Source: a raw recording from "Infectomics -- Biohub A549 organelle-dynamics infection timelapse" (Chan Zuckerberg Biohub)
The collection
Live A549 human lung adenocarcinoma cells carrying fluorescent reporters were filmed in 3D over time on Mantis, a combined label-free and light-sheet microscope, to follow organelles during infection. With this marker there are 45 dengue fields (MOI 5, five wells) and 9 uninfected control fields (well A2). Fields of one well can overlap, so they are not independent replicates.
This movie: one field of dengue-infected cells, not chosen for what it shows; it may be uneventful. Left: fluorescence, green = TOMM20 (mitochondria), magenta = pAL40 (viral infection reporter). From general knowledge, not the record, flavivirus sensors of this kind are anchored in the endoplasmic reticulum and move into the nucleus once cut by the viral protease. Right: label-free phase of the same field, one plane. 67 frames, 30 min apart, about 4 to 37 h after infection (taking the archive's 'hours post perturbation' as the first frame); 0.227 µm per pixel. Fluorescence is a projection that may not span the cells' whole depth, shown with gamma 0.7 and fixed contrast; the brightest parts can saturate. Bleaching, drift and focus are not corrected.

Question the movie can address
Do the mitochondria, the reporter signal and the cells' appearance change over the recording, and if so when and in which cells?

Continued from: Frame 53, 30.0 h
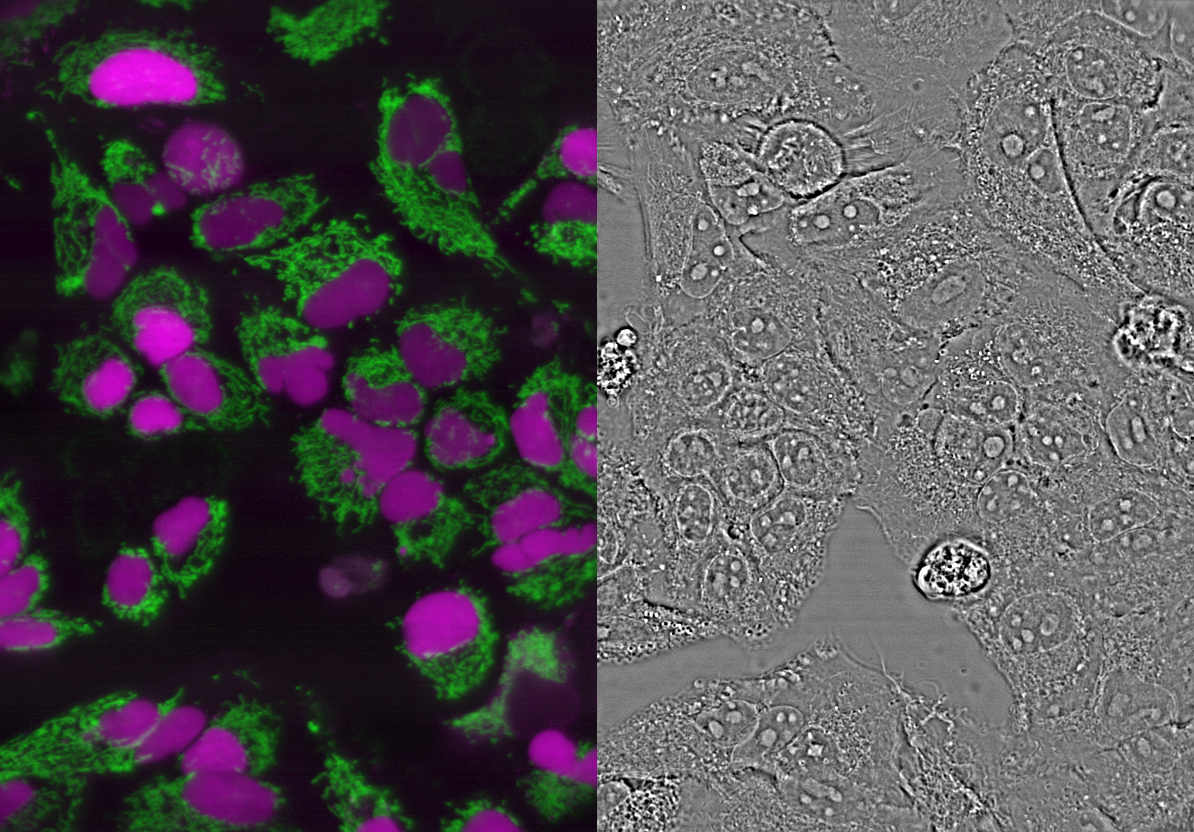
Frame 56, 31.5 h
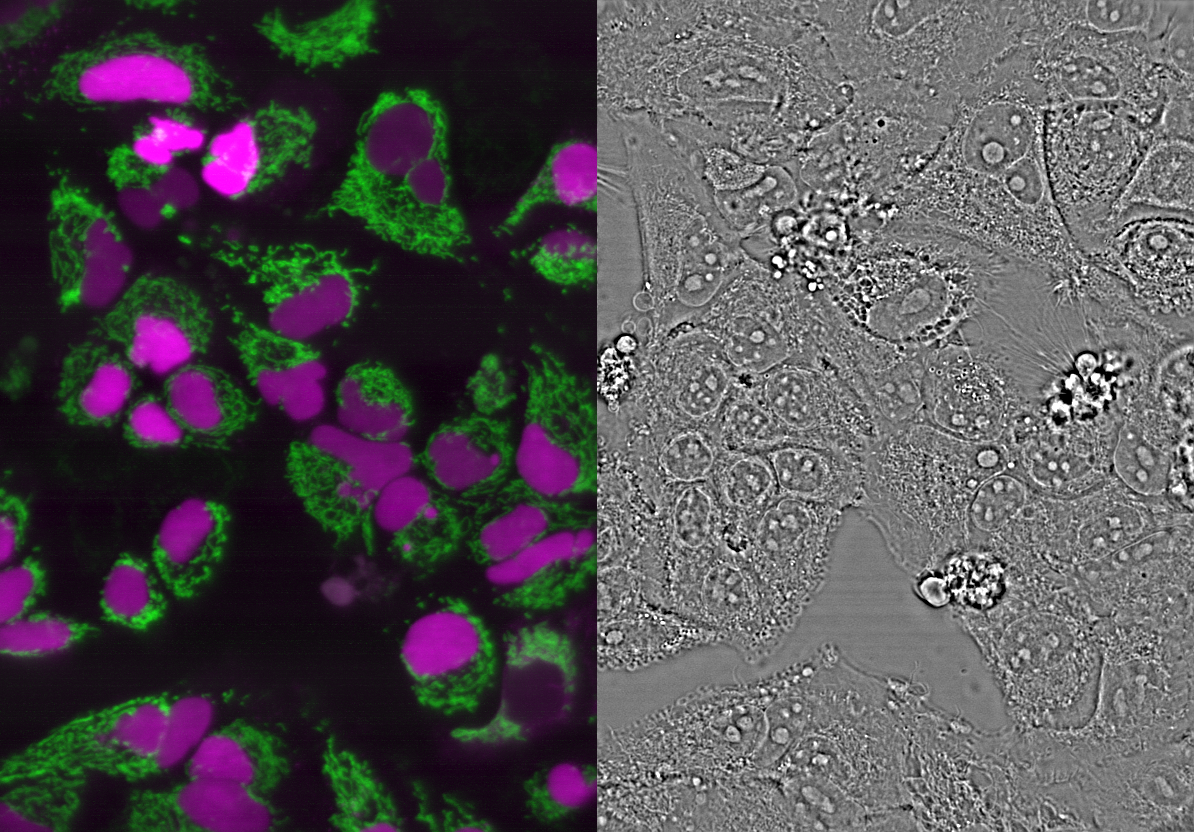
Death is becoming more frequent: at least two more cells die in 90 minutes, and probably three. The cell just below the mitotic one has a smooth reporter-positive nucleus and tubular mitochondria at 30.0 h. By 30.5 h it is a bleb cluster, with its mitochondrial network gone and only faint reporter bodies left. It had cleared its dark vacuoles an hour earlier, so clearing them is no guarantee of recovery. At the right margin, beside the older corpse, another labelled nucleus present at 30.0 h is replaced by blebs at 30.5 h. A cell right of centre keeps an intact nucleus and network through 31.0 h, then by 31.5 h is a bleb cluster with compacted TOMM20 and no nuclear reporter. Apoptosis is likely and dengue a plausible cause, but the first and last of these held only moderate reporter, so its level again fails to predict death.

The intensely labelled mitotic cell confirms its division: two daughters hold reporter-filled nuclei by 30.5 h, and residual cytoplasmic reporter then clears. Their nuclei become lobed by 31.5 h, so lobing can arise anew after envelope reassembly, probably through cytoskeletal or organelle pressure.

Beside the first victim, a cell gathers vacuole-like bodies around its nucleus while its mitochondria stay tubular.

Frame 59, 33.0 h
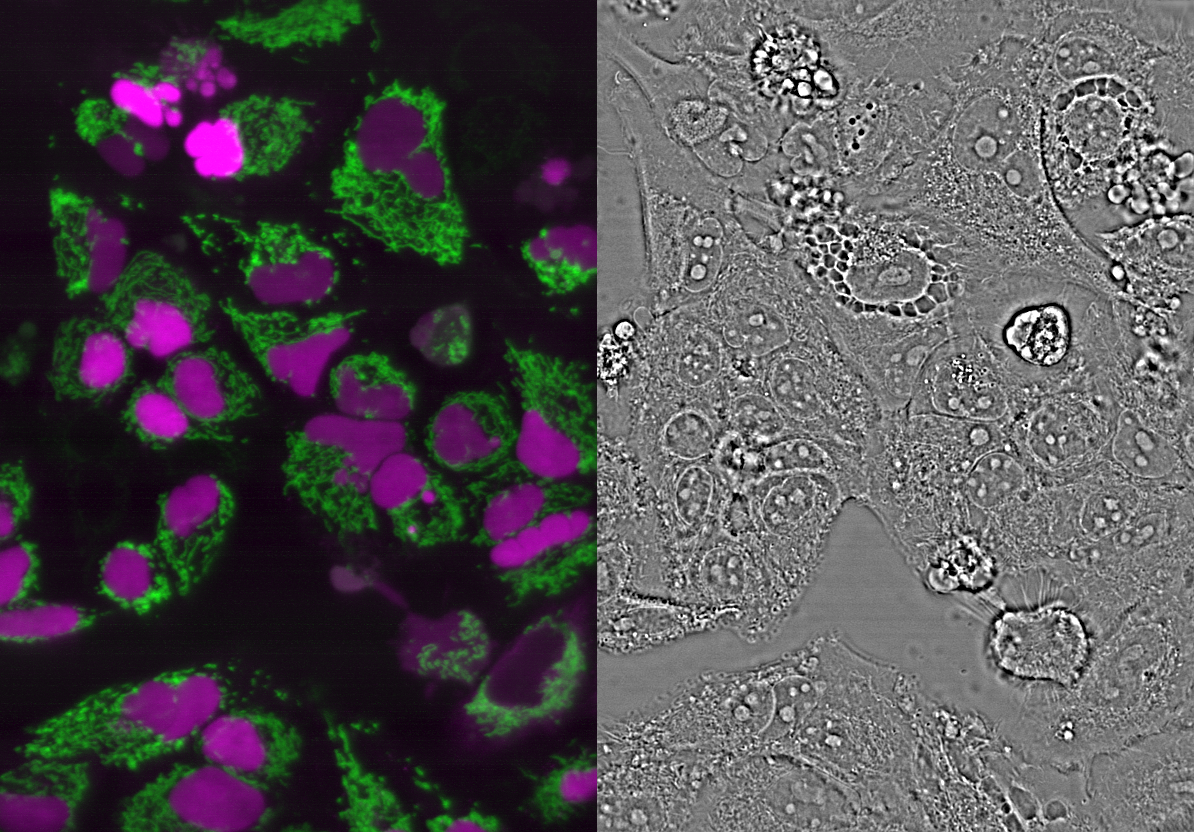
At least three more cells die, this time including one of the most intensely reporter-labelled and one almost unlabelled. At the upper left, the cell above the recently divided bright daughters starts contracting at 32.0 h. It is a bleb cluster by 32.5 h, and by 33.0 h its reporter lies in several small bodies, as expected if an apoptotic nucleus and cytoplasm fragment. Another, near the right edge, shrinks its nucleus at 32.5 h and blebs by 33.0 h. In the left cluster, a cell with no visible fluorescence has a clear nucleus at 31.5 h, then breaks up into refractile bodies from 32.0 h; its infection cannot be judged. Dengue may drive these deaths, but the bright daughters still survive with tubular mitochondria, although their nuclei are more lobed.

The strongly labelled cell beside the gap retracts at 32.5 h and rounds on fibres by 33.0 h. Its reporter disperses and its mitochondria shorten; without blebs, mitosis is more likely than death, pending daughters.

Vacuoles now swell into a honeycomb around the nucleus of the cell beside the first corpse seen at 30.5 h, and ring that of a nearly unlabelled upper-right cell. Endosomal or ER swelling is possible; the first cell's nucleus and mitochondria persist.

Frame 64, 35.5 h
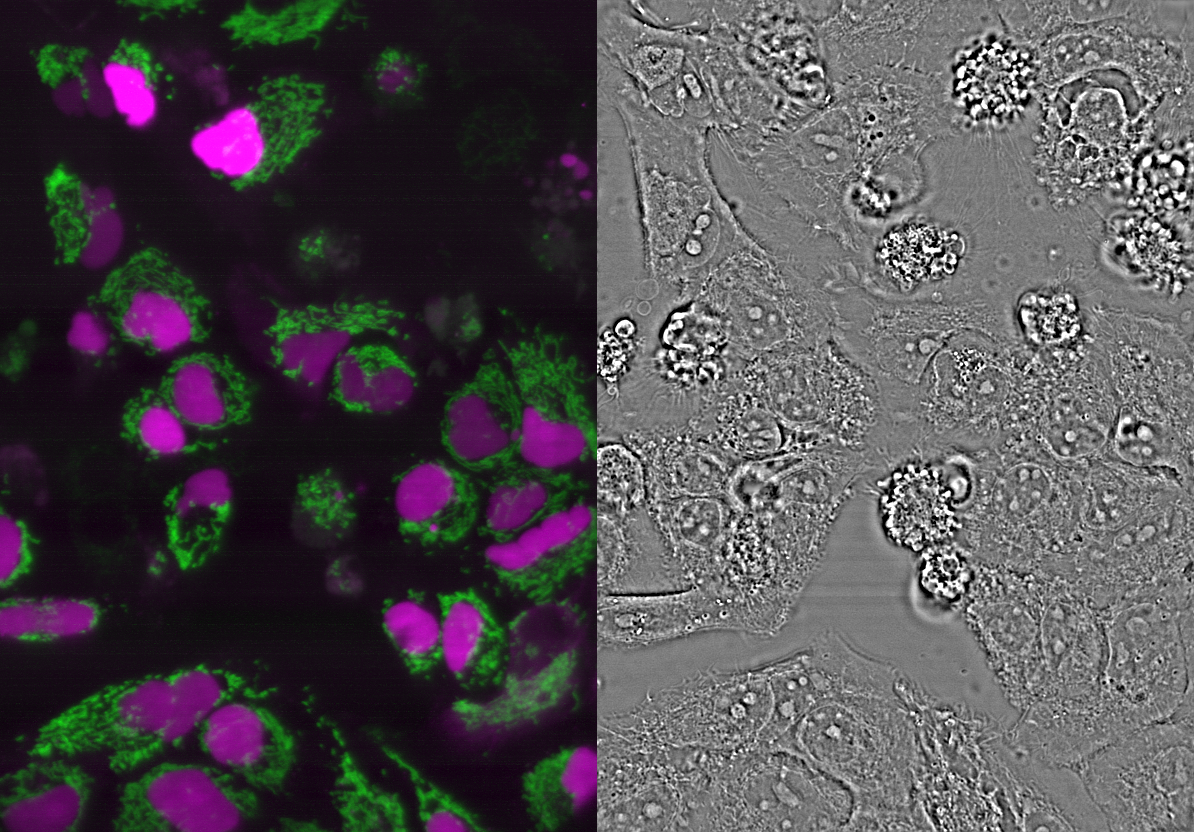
Death now becomes the dominant change: at least seven cells die in 2.5 h, most passing from an intact network to blebs within 30–60 minutes, as expected of apoptosis. The right-edge cell goes by 33.5 h; by 34.5 h so do a cell at the left margin and one of the two daughters born at 26.0 h beside the gap. The honeycomb cell keeps its nucleus and tubules through 34.5 h, then by 35.0 h is a bleb cluster with scattered TOMM20 fragments. Vacuoles were cleared in other cells but preceded death here, without proving cause. The large upper-central cell, the binucleate one long laden with vesicles, still has a full tubular network at 35.0 h and is gone by 35.5 h, although its nuclei held about half the reporter of central neighbours. The large central cell is already blebbing at 35.0 h. One cell in the left cluster dies with reporter retained in a shrunken body.

Clustered late deaths fit accumulating dengue damage. Imaging stress alone is a poor explanation, since uninfected fields filmed the same way show no such late rise in refractile corpses; dying neighbours could still contribute. The brightest upper-left daughters survive.

The rounded cell by the gap confirms its mitosis, with two reporter-filled nuclei by 33.5 h. In the nearly unlabelled upper-right cell, vacuoles apparently merge into a crescent around a persisting nucleus.

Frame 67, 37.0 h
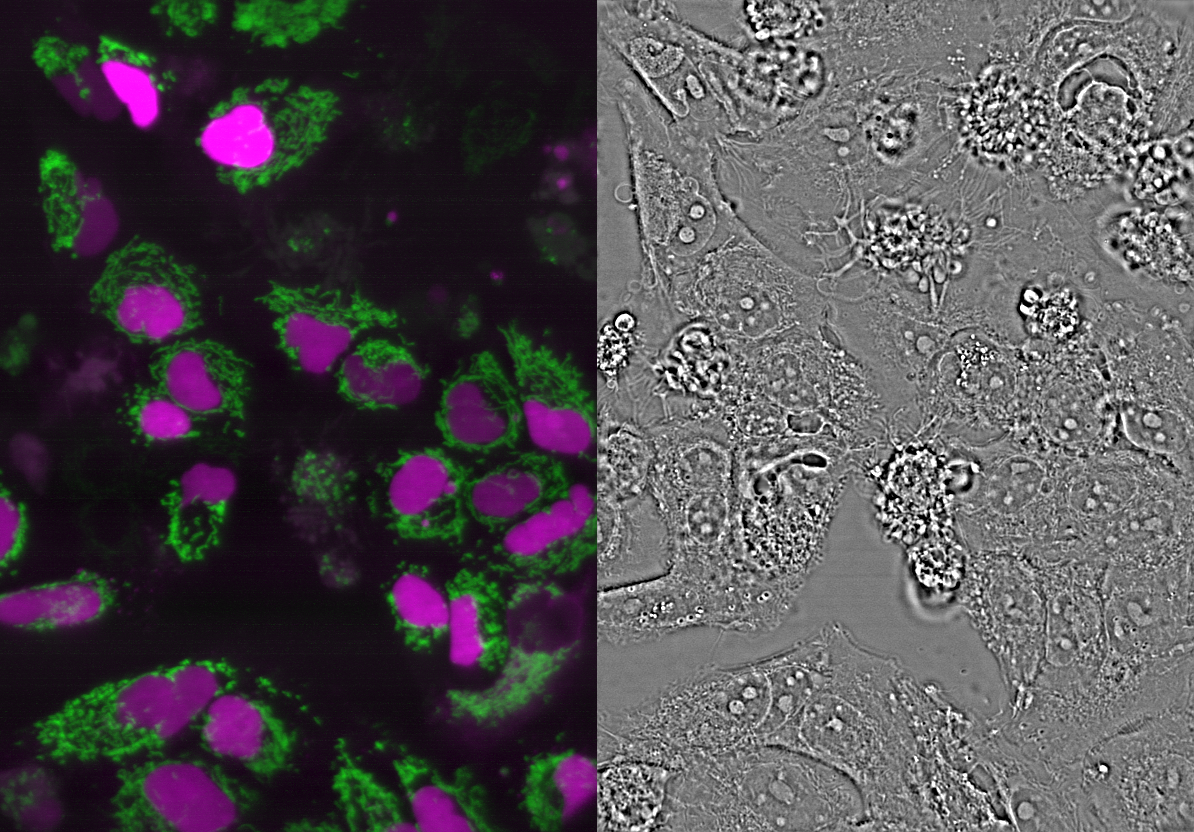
Cells already dead now lose membrane integrity, while only one clear new death appears. In the left cluster, the shrunken body that still held reporter at 35.5 h spreads into a faint haze by 37.0 h. The smooth reporter blister on the corpse beside the gap also fades by 36.5 h. Both fit leakage during secondary necrosis, the usual fate of uncleared apoptotic cells in culture. The corpse of the honeycomb cell sends out thin, branching protrusions, perhaps apoptotic membrane extensions. The lower-left corner cell keeps its nuclear reporter at 36.0 h. At 36.5 h it has contracted and its mitochondria have fragmented while its nucleus, still outlined, has lost about 40% of its reporter; by 37.0 h it is a bleb cluster. Reporter loss, contraction and mitochondrial collapse therefore begin within the same half hour.

Death has not clearly kept accelerating, though 1.5 h is short. The brightest upper-left daughters and most other survivors keep reporter-filled nuclei and tubular mitochondria. The upper-right cell still carries its large vacuolar crescent around an intact nucleus. Across this field, nuclear reporter accumulation precedes any visible mitochondrial collapse, which comes mainly with death. Uninfected fields show neither the nuclear reporter nor the late deaths, so both are probably consequences of infection, though which dying cells were productively infected is not shown.

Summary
Dengue translates its polyprotein at the endoplasmic reticulum, where its protease probably cuts the anchored pAL40 reporter and lets it enter the nucleus. At 4.0 h most A549 cells hold reporter in the cytoplasm or only faintly in the nucleus. Nuclear reporter rises in several non-dividing cells by 9.0 h and in more by 11.0 h. Between 14.0 and 16.0 h two cells lose cytoplasmic reporter as their nuclei gain it, the best sign of release; in one, nuclear signal nearly doubles while cytoplasmic signal halves. Cells keep dividing until about 33 h. Reporter disperses when the nuclear envelope opens and refills the daughter nuclei, so mitosis must be separated from new cleavage.

TOMM20-labelled networks move, encircle nuclei and often shorten at mitosis, but mostly stay tubular in interphase. Large vacuole-like bodies come and go in single cells from 18.5 h. Death begins by 23.0 h, recurs from 26.0 h and claims at least seven cells between 33.0 and 35.5 h. Dying cells bleb, probably by apoptosis, and their mitochondria compact or fragment. By 37.0 h some corpses leak reporter, while many reporter-positive cells survive.

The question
The movie largely answers this. Reporter clearly changes: it is mainly cytoplasmic or faint at 4.0 h, nuclear in several cells by 9.0–11.0 h, and nuclear in most labelled cells by 17.0 h. In uninfected fields, nuclei stay dark to 37 h although cells divide, while two other dengue wells show the same nuclear build-up. Refractile dying material in phase grows from about 0.5% to 9% of this field and also rises late in those two wells, but not in three uninfected fields. Infection therefore probably drives both changes, with the caution that all controls share one well. Mitochondria show no general infection-linked change at this resolution; tubules persist around bright nuclei at 30.0 and 37.0 h, and collapse comes with death. Some upper cells already had swollen mitochondria at 4.0 h. Other work found that dengue protease cleaves mitofusins and impairs fusion in A549 cells [PMC4696832]; a subtle shift of that kind could be missed here. Reporter level does not predict which cells die, and without an independent viral marker productive infection of any one cell is unproven.

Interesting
1. Strong nuclear reporter does not block division. The intensely labelled upper-left cell rounds at 30.0 h and forms two daughters by 30.5 h. The division is certain; productive infection is not. Dengue may permit cycling, or the reporter may overstate infection. Pair lineage tracking with NS3 or viral RNA staining, and include protease-inhibited cells.

2. Death is abrupt, often following a tubular network by 30–60 minutes. The timing is reliable at this sampling; apoptosis is probable. A rapid commitment step may precede any change in mitochondrial form. Film a caspase reporter with a membrane-potential dye every few minutes, with and without caspase inhibition.

3. Vacuole-like bodies swell and clear within hours, with mixed outcomes. The left-margin cell clears them by 21.0 h and dies by 23.0 h; another clears them by about 29.5 h and dies by 30.5 h; a third dies as a full honeycomb at 35.0 h; two that cleared them survive, and one living cell holds a large crescent at 37.0 h. Related Zika virus causes ER-derived vacuoles and paraptosis-like death [PMC6971992], so ER swelling is a candidate, but macropinocytosis or endosomal swelling remain possible. Test with ER and endosomal markers and dextran uptake, comparing rates in uninfected fields.

